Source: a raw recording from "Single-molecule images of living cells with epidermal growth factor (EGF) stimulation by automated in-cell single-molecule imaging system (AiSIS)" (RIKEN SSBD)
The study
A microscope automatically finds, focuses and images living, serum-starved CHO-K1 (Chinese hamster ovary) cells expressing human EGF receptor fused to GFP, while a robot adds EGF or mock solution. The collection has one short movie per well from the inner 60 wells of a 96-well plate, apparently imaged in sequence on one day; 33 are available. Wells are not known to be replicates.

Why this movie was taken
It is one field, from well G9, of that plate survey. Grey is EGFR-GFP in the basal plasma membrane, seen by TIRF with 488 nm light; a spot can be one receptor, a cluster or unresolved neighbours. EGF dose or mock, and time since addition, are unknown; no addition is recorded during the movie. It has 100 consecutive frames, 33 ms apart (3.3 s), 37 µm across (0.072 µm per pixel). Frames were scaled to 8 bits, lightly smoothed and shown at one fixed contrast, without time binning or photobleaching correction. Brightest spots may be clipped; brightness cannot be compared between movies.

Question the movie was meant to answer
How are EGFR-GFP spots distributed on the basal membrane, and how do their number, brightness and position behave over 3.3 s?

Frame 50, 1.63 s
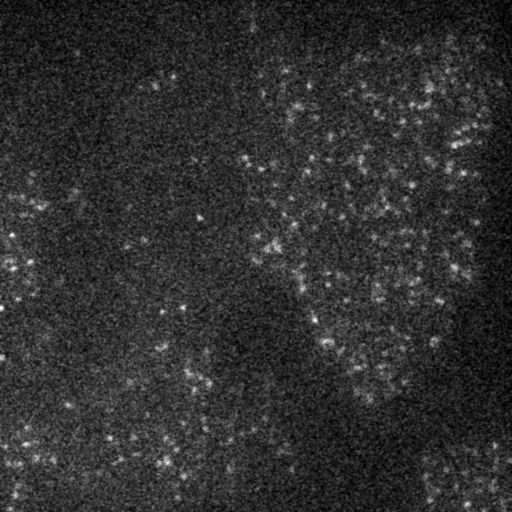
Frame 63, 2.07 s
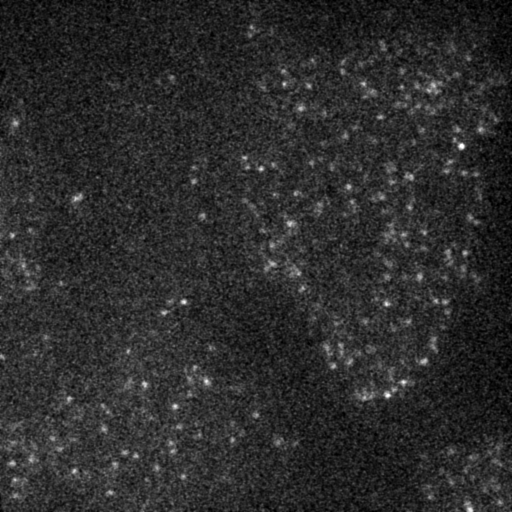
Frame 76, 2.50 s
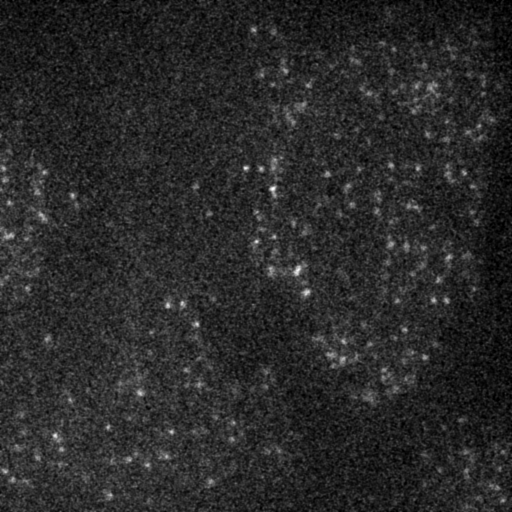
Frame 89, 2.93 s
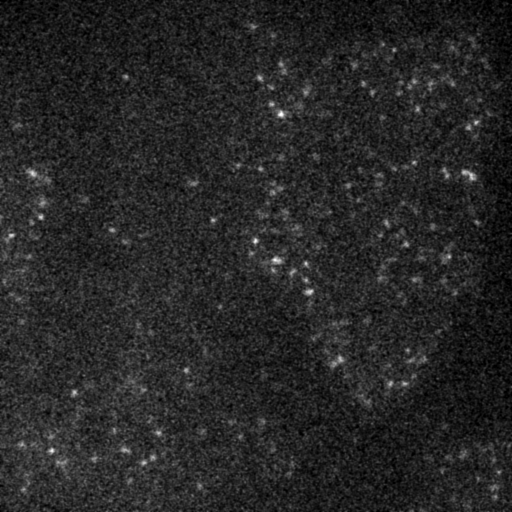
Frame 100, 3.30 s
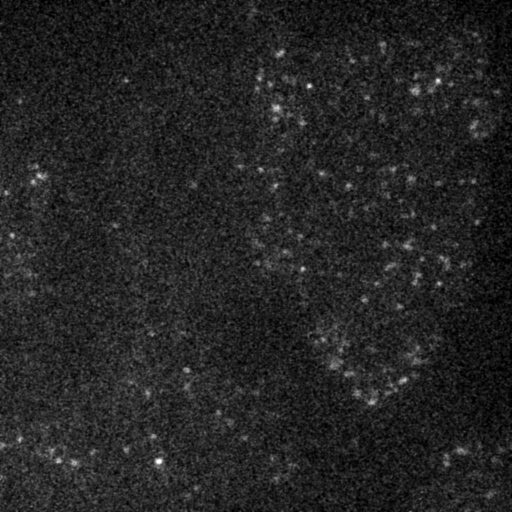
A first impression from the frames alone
The tip margin regains EGFR-GFP spots and signal while the rest of the cell fades. Seen in the frames and notes: tip spots roughly double between about 1.5 and 2.1 s, and the margin ends near 70% of its starting signal. The interior falls to about a fifth to a third, and the right margin fades like the interior. Bleaching alone cannot raise a signal. Inference: linked spots move about 0.35 µm in 0.33 s, roughly 0.1 µm2/s if diffusive, so they would spread only about 0.4 to 0.5 µm in half a second. That could feed a thin rim but not a wide zone, unless faster unlinked receptors contribute. Fresh receptors arriving around the edge from upper membrane, or the margin settling toward the glass, are both open.

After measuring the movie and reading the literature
Cell edges stay bright while the middle bleaches
As the imaging light bleaches labelled growth-factor receptors under one cell, the outer micrometre of most of its edge keeps more signal than the middle, most at one pointed tip; unbleached receptors wandering in is the likeliest cause, but weaker light at the edge is not ruled out.

First, what could not be settled. No dye or second TIRF angle shows membrane height, the upper membrane was not imaged, and no other movie was available. A model in which the rim simply bleaches more slowly fits as well as receptor refill, with two more parameters.

What is seen is clear. Under continuous light the cell's interior falls to about a fifth to a third in 3.3 s, but the outer micrometre of the lower tip ends near 0.8, falling to about 0.54 at 1-2 µm and below 0.3 beyond 2 µm. Cutting the outline into 16 pieces, the rim kept more than deeper membrane in 13 of 14 measurable pieces, or 9 of 10 with clean background. The right margin takes part, contrary to the first reader. Of two other partial cells, one shows the gradient and one only weakly.

The reported rise is a bump around 1.8-2.2 s: signal goes up 1.5-fold, bright spots go from about 3 to 8 per frame, then both return. It is absent in 18 interior patches, but other edge pieces rise as much or more, so the tip is not special. The rim holds only some 26-39 molecule-equivalents. Random arrivals reach the ratio in 9-26% of simulations but the absolute increase in only 0.5-6.5%, so chance is likely, not proven, and a brief approach to the glass stays open.

For the lasting gradient I favour refill. TIRF bleaches membrane on the glass, while receptors on the sides and top remain fluorescent and can wander in. Late rim spots are as bright as deep ones and vanish at the same rate, which weaker edge light would not predict. Rim spots begin as often as they end while deep ends outnumber beginnings, in the same direction for 6 of 6 tracking settings, though p is below 0.05 in only 3. Against refill, the tip wants faster diffusion (0.8-1.2 µm2/s) than tracked receptors show (0.09-0.15), the lower-left fit wants almost none, and inward crossings are few and not consistent.

Smoothing, fixed contrast and drift cannot make this pattern. Refill of bleached membrane is the basis of TOCCSL and FRAP, and EGFR-GFP in CHO cells has known mobility. What is left is a local measurement and a practical warning: bleaching rates and spot counts here depend on distance from the cell edge. The source passages read do not mention it.

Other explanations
Weaker light, hence slower bleaching, where the edge is lifted: about 20% for the gradient. For: fits as well. Against: the fits need 50-100% less bleaching at the rim, so rim spots should be clearly dimmer and last longer; they are neither. That test is moderate only, since spots were selected above a brightness threshold and track ends include linking loss and blinking.
Margin settling toward the glass: about 7% for the gradient, about 20% for the bump. For: several tip spots brighten over the same frames, and the absolute bump is rare in simulations. Against: no rise in the 14-40 px zone, no edge advance. Untested directly.
Dark-state return of GFP: adds spots everywhere; an edge gradient is not expected; about 4%.
Uneven laser or field stop: about 3%. Most edge pieces in different orientations show the gradient, but the straight top boundary may be an illumination edge.
Vesicle delivery or active flow: under 5%; none seen by eye, not formally tested.
Processing: the movie is unbinned, not projected or averaged. Fixed 8-bit contrast and 0.8-px smoothing cannot create a 1-2 µm gradient or a bump in one region. My own averaging used 6-15 frames; the per-frame traces show the same bump.

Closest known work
Nearest: PMC10257147 (passages opened), TOCCSL: unbleached membrane molecules diffuse into a bleached aperture and reappear as single spots in hundreds of ms to seconds. Same physics; differs in that an aperture pulse is used, not continuous light bounded by the cell's own edge.
PMC6650801 (passages opened): EGFR-eGFP in CHO cells; D 0.11 to 0.07 µm2/s with EGF; stripe FRAP slow time 13 to 21.9 s, plus a fast component near 1.7 s that may be dark-state return; long illumination of one spot depletes distant receptors. Same protein and host cell; no TIRF footprint rim.
PMC6076334 (passages opened): same system, D 0.11 to 0.051 µm2/s; no rim analysis in passages read.
PMC3415426 (abstract seen in a check, not opened): recovery modelling with bleaching during image capture.
Left as new: only the measured edge-to-core retention for EGFR-GFP in this one field, and the practical warning that bleaching rates and spot counts depend on distance from the edge.

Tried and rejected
Low-threshold spot counts (LoG >15) were dominated by camera noise (about 4-6 false spots per 1000 px). Upper-left edge pieces have background too poor for rise ratios (values up to 14). The late/early ratio map was dominated by haze outside cells. The first tip track list included other cells by mistake and was replaced. Contour crossings were too few to prove flow. The first simulation with identical spots (ratio reached in 0.7% at D 0.1, 11-13% at D 0.3-0.8) was replaced by one with varied brightness. A wider D range did not improve the tip fit beyond 0.094.

